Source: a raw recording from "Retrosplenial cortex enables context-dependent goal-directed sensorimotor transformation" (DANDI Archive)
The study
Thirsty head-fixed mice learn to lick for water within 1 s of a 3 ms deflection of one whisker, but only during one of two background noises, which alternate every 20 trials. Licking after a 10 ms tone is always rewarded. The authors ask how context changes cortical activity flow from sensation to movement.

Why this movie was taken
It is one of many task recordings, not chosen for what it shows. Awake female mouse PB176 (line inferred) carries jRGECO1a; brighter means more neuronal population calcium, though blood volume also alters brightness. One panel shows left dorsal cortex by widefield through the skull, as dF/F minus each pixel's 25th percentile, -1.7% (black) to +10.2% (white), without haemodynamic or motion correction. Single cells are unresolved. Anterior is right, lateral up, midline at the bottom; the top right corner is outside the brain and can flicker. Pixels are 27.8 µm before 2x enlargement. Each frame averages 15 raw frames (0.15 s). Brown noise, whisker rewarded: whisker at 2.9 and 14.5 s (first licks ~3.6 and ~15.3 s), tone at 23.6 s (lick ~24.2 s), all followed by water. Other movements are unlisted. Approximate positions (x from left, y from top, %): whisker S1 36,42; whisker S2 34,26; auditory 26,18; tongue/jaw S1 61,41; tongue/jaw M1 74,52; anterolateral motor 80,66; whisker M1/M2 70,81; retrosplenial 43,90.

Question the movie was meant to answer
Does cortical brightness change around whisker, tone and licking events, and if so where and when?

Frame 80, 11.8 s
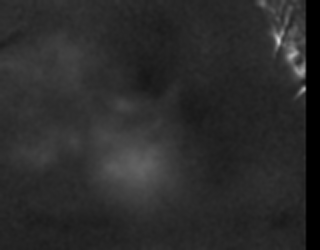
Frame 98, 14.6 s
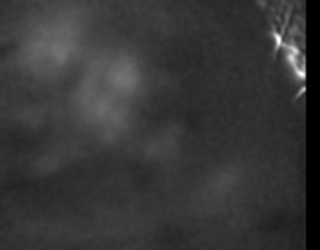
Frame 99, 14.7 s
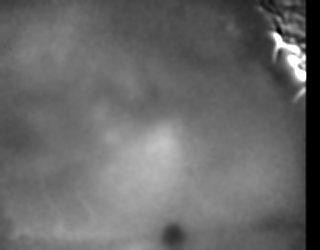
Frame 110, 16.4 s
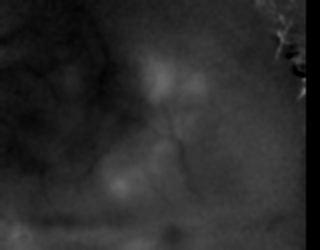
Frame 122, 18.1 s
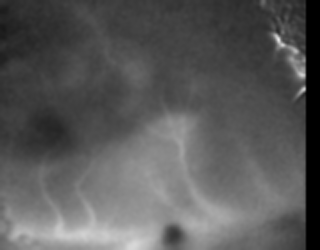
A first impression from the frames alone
Activity may circulate slowly around whisker S1: limb/trunk, then posterior visual, then auditory/temporal, then limb/trunk again. The notes describe a lateral-to-limb order but do not join it to the posterior stage. In the frames, limb/trunk fading is followed by posterior brightening at 11.5 to 12.8-13.5 s, 21.2 to 22.6 s and 28.2 to 29.4 s. Auditory/temporal cortex then switches on at about 13.2, 22.9 and 29.7 s. In the second case the limb field follows at 23.3 s. Weaker partial versions occur at 0.5-0.8 s (limb to posterior) and 2.2-3.0 s (limb, posterior, weak auditory). Rotating and travelling waves are known in mouse cortex, but these stages last roughly 0.3-1.5 s each and look like jumps between areas, so this may be a slow switching of area states. Alternatives are ordered body, eye and face movements, or chance in a small sample. The 18.6-18.9 s episode is a counterexample, because auditory signal follows the limb field while probable visual cortex is at a minimum. Confidence is low to moderate.

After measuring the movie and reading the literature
Separate cortical flashes, not an established slow loop
In one 30-second clip three patches of mouse cortex light up at different times, but only one of the three named episodes passes through all the proposed steps, so a repeating circle around the whisker area is not established.

First, what is missing or against. The claim needs a whole-session direction test, haemodynamic correction and body/eye video; none could be run. Within the movies, 1 of 3 named episodes shows all four stages, and 0 of 4 other calcium movies shows significant rotation.

Three cortical fields do flash separately: limb/trunk, posterior, and a posterior-lateral patch that may be auditory or temporal. The 22.8-23.4 s episode passes from posterior to lateral to limb, after a limb phase. In the first episode the posterior brightening at 11.5-12.8 s is within noise and the posterior and lateral patches rise one 0.15 s frame apart at 13.05-13.2 s. In the third, posterior starts at a limb peak and the clip ends before any return. The reverse order also occurs, at 17.7-18.15 s.

Evidence for direction exists. A signed-rotation measure is positive, p about 0.01, in 40 of 40 ROI jitters, and around the 99th percentile of random area triples; its false-positive rate in 500 phase-randomised runs was 3.8%. But the areas were chosen after viewing, raw step counts go from 9:2 to 10:11 with a lower threshold, and without the windows in which the lateral patch precedes limb the measure falls to 9.3, p=0.45. The first reader's limb-to-posterior-to-lateral windows add little. So the bias is not the stated loop.

Repetition is absent but weakly tested: injected sequences were detected in 3-33% of runs. PB185 favours forward steps in one raw measure (7:3, p=0.01), lost after global subtraction; PB178 turned backwards in another (p=0.01).

Cause is untested. In this clip 6 of 7 limb onsets fall near flicker of the non-brain corner, a movement hint (p=0.002); posterior (2/6) and lateral (1/4) do not. At the same threshold the limb link appears in 0 of 4 other movies, so I do not generalise it. No travelling wave is seen: patches stand with gaps between them, although 0.15 s averaging would hide fast propagation and can blur one-frame leads. Blood signals are uncorrected, and the tdTomato control moves by several percent at these sites during licking.

The nearest paper opened, PMC5883328, shows that movement and arousal affect limb, auditory, visual and barrel areas with different signs and timing. Area successions and motifs are described in PMC8385384 and PMC12871110. The source-paper passages read use zero-lag correlation and aligned averages.

Verdict: flashes are seen; the loop is not supported. A directional bias in this one clip remains possible, about 10%.

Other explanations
1) Real preferred order among area states without a wave, about 12%. For: rotation p about 0.01 and order 9/2, 11/2, 15/4. Against: 10/11 at the lower raw threshold, areas chosen after viewing, one complete loop, 0 of 4 other movies (low power).

2) An auditory/temporal flash that precedes limb onset and movement, about 10%. For: 8.1, about 10.2-10.65 and 22.95 s; these windows carry most rotation. Against: 2 of 4 auditory onsets at 1.5% are followed by limb within 1.05 s; absent before 18.15 and 26.4-26.7 s; lag asymmetry null, p=0.94.

3) Movement sequence (body, then eye/face) ordering all three, about 6%: limb onsets are near corner movement here (6/7) but posterior and auditory are not, and 0 of 4 other movies shows the limb link.

4) Haemodynamic signal making the order, about 5%. For: no correction, visible vessels, control moves by up to about 4% at these ROIs during licking. Against: almost no discrete control events outside licking; rises within 1-2 frames.

5) Continuous travelling or rotating wave, about 2%. For: limb-seeded lag map shades to about 1 s posteriorly; limb-to-posterior p=0.10, posterior-to-auditory p=0.06. Against: separate standing patches with gaps.

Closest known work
Nearest: PMC5883328 (keyword passages opened). Widefield voltage imaging of left hemisphere: locomotion depolarises limb and auditory cortex and hyperpolarises barrel cortex and LM, with biphasic limb, auditory and V1 time courses. Same: areas around barrel cortex follow movement and arousal with different signs and timing. Differs: running, voltage, no cycle.

PMC8385384 (opened): spontaneous widefield activity; regions activate 'transiently and sometimes in spatial succession'; sensorimotor cortex a terminus during movement. No limb-visual-auditory loop in passages read.

PMC12871110 (opened): 17 recurring 1 s motifs with local visual, retrosplenial and parietal bursts, some before movement. No slow cycle among motifs.

PMC10015011 (opened): sources, sinks, saddles, standing waves in awake mouse voltage imaging. No such loop in passages read.

PMC11136495 (opened): dorsal and lateral cortex aligned to movement and arousal; no cycle in passages read.

Rotating-wave papers are known from memory only; searches did not return them. Left as new: only an unreplicated directional bias in one clip.

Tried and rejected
Winner-take-all counts in this clip were not significant (14/6 raw, 13/6 global-subtracted, both p=0.12); phase turns were 0.05 raw (p=0.98) and 3.33 global-subtracted (p=0.05). A periodic-injection control was invalid because shifted periodic signals still rotate, and an earlier sine control was also missed (p=0.12); aperiodic injections showed low power. My earlier statement that the rotation test gives 10% false positives rested on 30 runs; 500 phase-randomised runs gave 3.8%, so that objection is withdrawn. My earlier movement explanation was too broad and is narrowed to this clip. In other movies the corner link had isolated low p-values: posterior in PB178, p=0.024 and 0.040, and limb in the same mouse, p=0.026 with n=3, among many tests. Patch identity: the 'auditory/temporal' ROI lies posterior to the atlas auditory point (17% against 26% from left) and tone-onset maps did not settle it. Averaging and excerpting: 0.15 s averaging means one-frame leads (posterior to auditory at 13.05-13.2 s, auditory to limb at 8.1-8.25 s) are barely resolved and may be reordered; the clip end cuts case 3. The per-pixel 25th-percentile offset cannot change timing.

